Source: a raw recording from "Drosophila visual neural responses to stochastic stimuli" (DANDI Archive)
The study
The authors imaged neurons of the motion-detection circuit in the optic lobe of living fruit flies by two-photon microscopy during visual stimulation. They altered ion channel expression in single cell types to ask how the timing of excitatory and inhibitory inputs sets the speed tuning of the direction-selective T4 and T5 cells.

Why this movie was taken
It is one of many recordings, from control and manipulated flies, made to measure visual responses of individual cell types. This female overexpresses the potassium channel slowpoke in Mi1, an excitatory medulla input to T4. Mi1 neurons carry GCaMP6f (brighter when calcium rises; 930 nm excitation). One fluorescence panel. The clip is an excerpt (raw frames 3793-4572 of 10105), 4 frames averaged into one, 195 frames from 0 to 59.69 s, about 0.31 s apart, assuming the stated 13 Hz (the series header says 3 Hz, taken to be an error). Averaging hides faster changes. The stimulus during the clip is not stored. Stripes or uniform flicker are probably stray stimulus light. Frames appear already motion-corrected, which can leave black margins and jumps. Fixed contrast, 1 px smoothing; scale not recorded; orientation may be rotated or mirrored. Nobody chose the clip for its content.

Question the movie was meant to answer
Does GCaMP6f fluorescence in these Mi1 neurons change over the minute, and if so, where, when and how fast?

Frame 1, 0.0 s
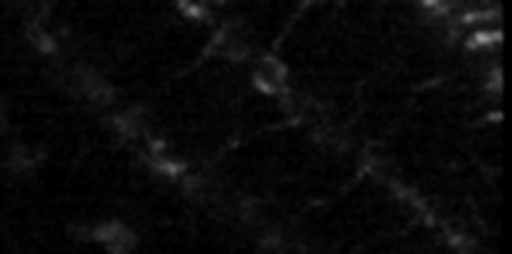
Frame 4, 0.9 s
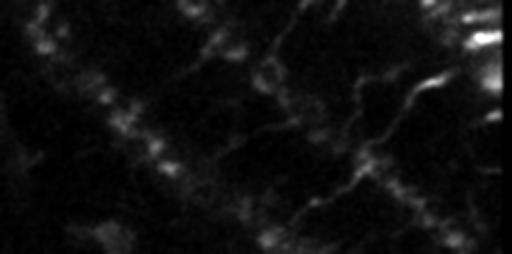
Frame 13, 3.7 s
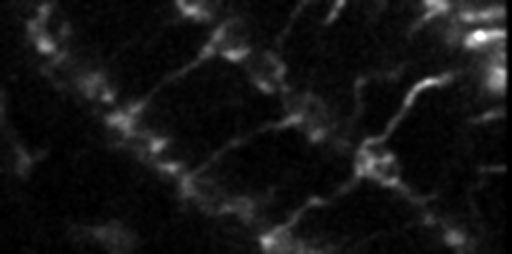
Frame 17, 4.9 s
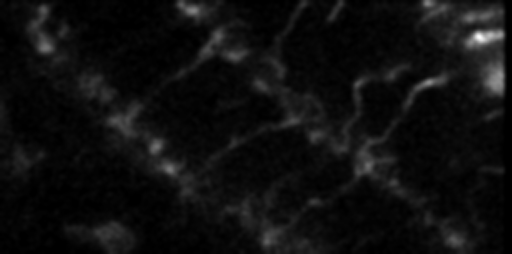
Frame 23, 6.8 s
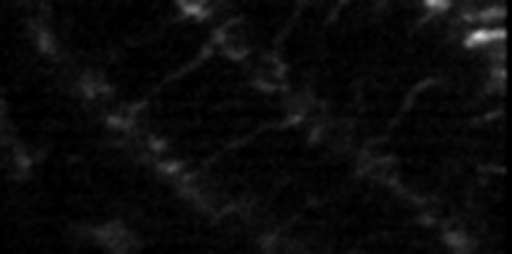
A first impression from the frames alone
One Mi1 column is relatively bright when the others are dim, suggesting it runs out of phase with the shared cycle. Seen: at 0.0 s, 8.3 s and more weakly 28.9 s, the same looped middle arbor and the same deep varicosity stand out. At 0.0 and 8.3 s most other columns are faint. The line joining the two runs roughly parallel to the traceable neurites, so they may belong to one cell although the link is not visible. Inference: a column with a receptive field elsewhere on the display would be excited at another time in the cycle, so the low phase would not be a pause in drive for every cell. A plane excursion onto that column late in the cycle could look the same.

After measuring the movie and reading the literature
One Mi1 column flashes alone, but in phase
In a living fly's visual system, two bright spots that probably belong to one Mi1 cell lit up together once while neighbouring columns were dim, but over six 10-second cycles that column followed the shared rhythm instead of running against it.

The stimulus and the full recording are unavailable, so the cause of any solo activity is untested. The central proposal, that this column runs out of phase, came out against in 6 of 6 cycles.

Mi1 cells are columnar, with one arbor in an outer medulla layer and one deeper, each cell reporting a small patch of the visual field (established knowledge). The first reader saw a looped arbor and a deep varicosity bright when other columns were faint.

What is seen: at 0.0 and 8.3 s the pair reaches 0.86 and 1.27 of its own 90th percentile while three neighbours are at 0.27-0.64; at 28.9 s the margin is small. Only 8.3 s, 1 of 3, exceeds in both spots what the rest of the image predicts. The pair is the brightest normalised column in 38 of 57 low-phase frames, but it is also less modulated than the others, and a joint flash occurs in 1 of 6 low phases.

The two spots vary together beyond the shared signal (partial r 0.56, null maximum 0.32). One seed map is clean, but two others include further structures, and the varicosity resembles another spot almost as much. One cell is therefore a probable inference; the joining neurite is not visible.

The column is not late. It correlates with its neighbours at 0.55-0.89 in every cycle and leads the others by 0.43 +/- 0.14 s in a 10 s cycle, while the other columns range from a 0.54 s lead to a 0.78 s lag. Nor is it unique: column C passes the same test at 27.1-27.7 s, so 2 of 4 columns have one low-phase episode each. Looser single-region events occur in 4 of 5 other movies, including the control.

Could the processing have made this? The flash fills one frame averaged from four raw frames, while the field was moving by 1-2 px and the soma was dim. Only rigid in-plane movement was corrected, so a short focus shift onto one cell could contribute; the confined difference map and look-alike frames argue against it. The excerpt has six cycles, too few for a rate. Eight-bit, smoothed display data limit amplitudes.

The simplest account is an ordinary Mi1 cell sharing a common response and once responding alone, perhaps to local contrast. Receptive fields about 16 degrees wide are published (PMC13211874). The source paper could not be opened. What remains new is small: one event in one column of one fly.

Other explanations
1. Fixed out-of-phase column. For: B/neighbour ratio at 7-10 s is 1.78, 1.64 and 1.57 in cycles 0, 1 and 3, and B wins 38 of 57 low frames. Against: 1.13, 1.05 and 1.18 in cycles 2, 4 and 5; positive correlation in 6 of 6 cycles and a lead of 0.43 s. About 0.03.

2. Brief focus shift that brings one cell's two arbors into the plane. For: the field moves up to 1.9 px near frames 28-29 and the soma is dim; frame 28 is a single averaged frame. Against: the frame-28 difference map is largely confined to the two spots; look-alike frames have loop values 0.076-0.130 against 0.156. About 0.15 for frame 28; open for frames 1 and 95.

3. Weaker modulation or slower decay. For: lower amplitude/mean. Explains much of the 38-of-57 count and perhaps frames 1 and 95, not the rise from 0.72-0.88 to 1.27 at frame 28.

4. Two different cells with similar drive. For: imperfect seed maps and the varicosity's match to E. About 0.15.

5. Display scaling or splice: fixed contrast and two separate spots rising together. About 0.01.

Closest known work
Nearest opened: PMC13211874 (passages). GCaMP6f two-photon imaging of Mi1, single-cell ROIs, spatiotemporal receptive fields from ternary noise, control width about 16 degrees. Same: each Mi1 cell reports a small patch, which predicts individual timing under structured stimuli. Differs: aligned averages, no slo. Left as new: one solo flash in one column of one slo fly, of unknown cause.

PMC6823504 (opened, passages): ArcLight and iGluSnFR in Mi1, full-field stochastic binary stimuli, about 13 Hz. Same cell type and rate; full-field light would drive columns together; not calcium.

PMC10882054 (opened, passages): variability between Tm9 cells in receptive field and kinetics. Same: differences between columns; differs: OFF pathway cell, wiring study.

PMC8371135 (opened, passages): receptive fields of Tm9 and T5; Mi1 only in the circuit scheme in the passages read. Arenz et al. 2017, cited in PMC13211874, was searched by title and not found.

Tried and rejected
- Antiphase or late phase: rejected (0 of 35 modulated regions beyond a quarter cycle in the main movie). In the other movies 10 of 161 are beyond it, 6 of them in one slo movie, so 'in phase' is claimed for the main movie only.
- Solo flash of D at 47.1 s: withdrawn.
- Late-cycle excess as a rule: mean residual at 7-10 s was 0.77, 0.45, -0.39, 0.01, -0.35, -0.06.
- Loop and varicosity unrelated: rejected, with the caveats given.
- Pairing check: B's best of seven deep spots is the nominated varicosity (0.46, next 0.10); D 0.87 and C 0.75 also match their own; A fails (0.47 for a neighbour, 0.34 for its own).
- Two-spot excesses at any phase: A 2, B 2, C 3, D 8 frames, null mean 0.4-0.6; joint deficits A 2, B 1, C 1, D 5. Deficits in A and D show that the prediction also errs downwards; none fell in the low phase.
- A check failed and a check printed nothing; redone as checks. NMF of other movies was mixed and unused.

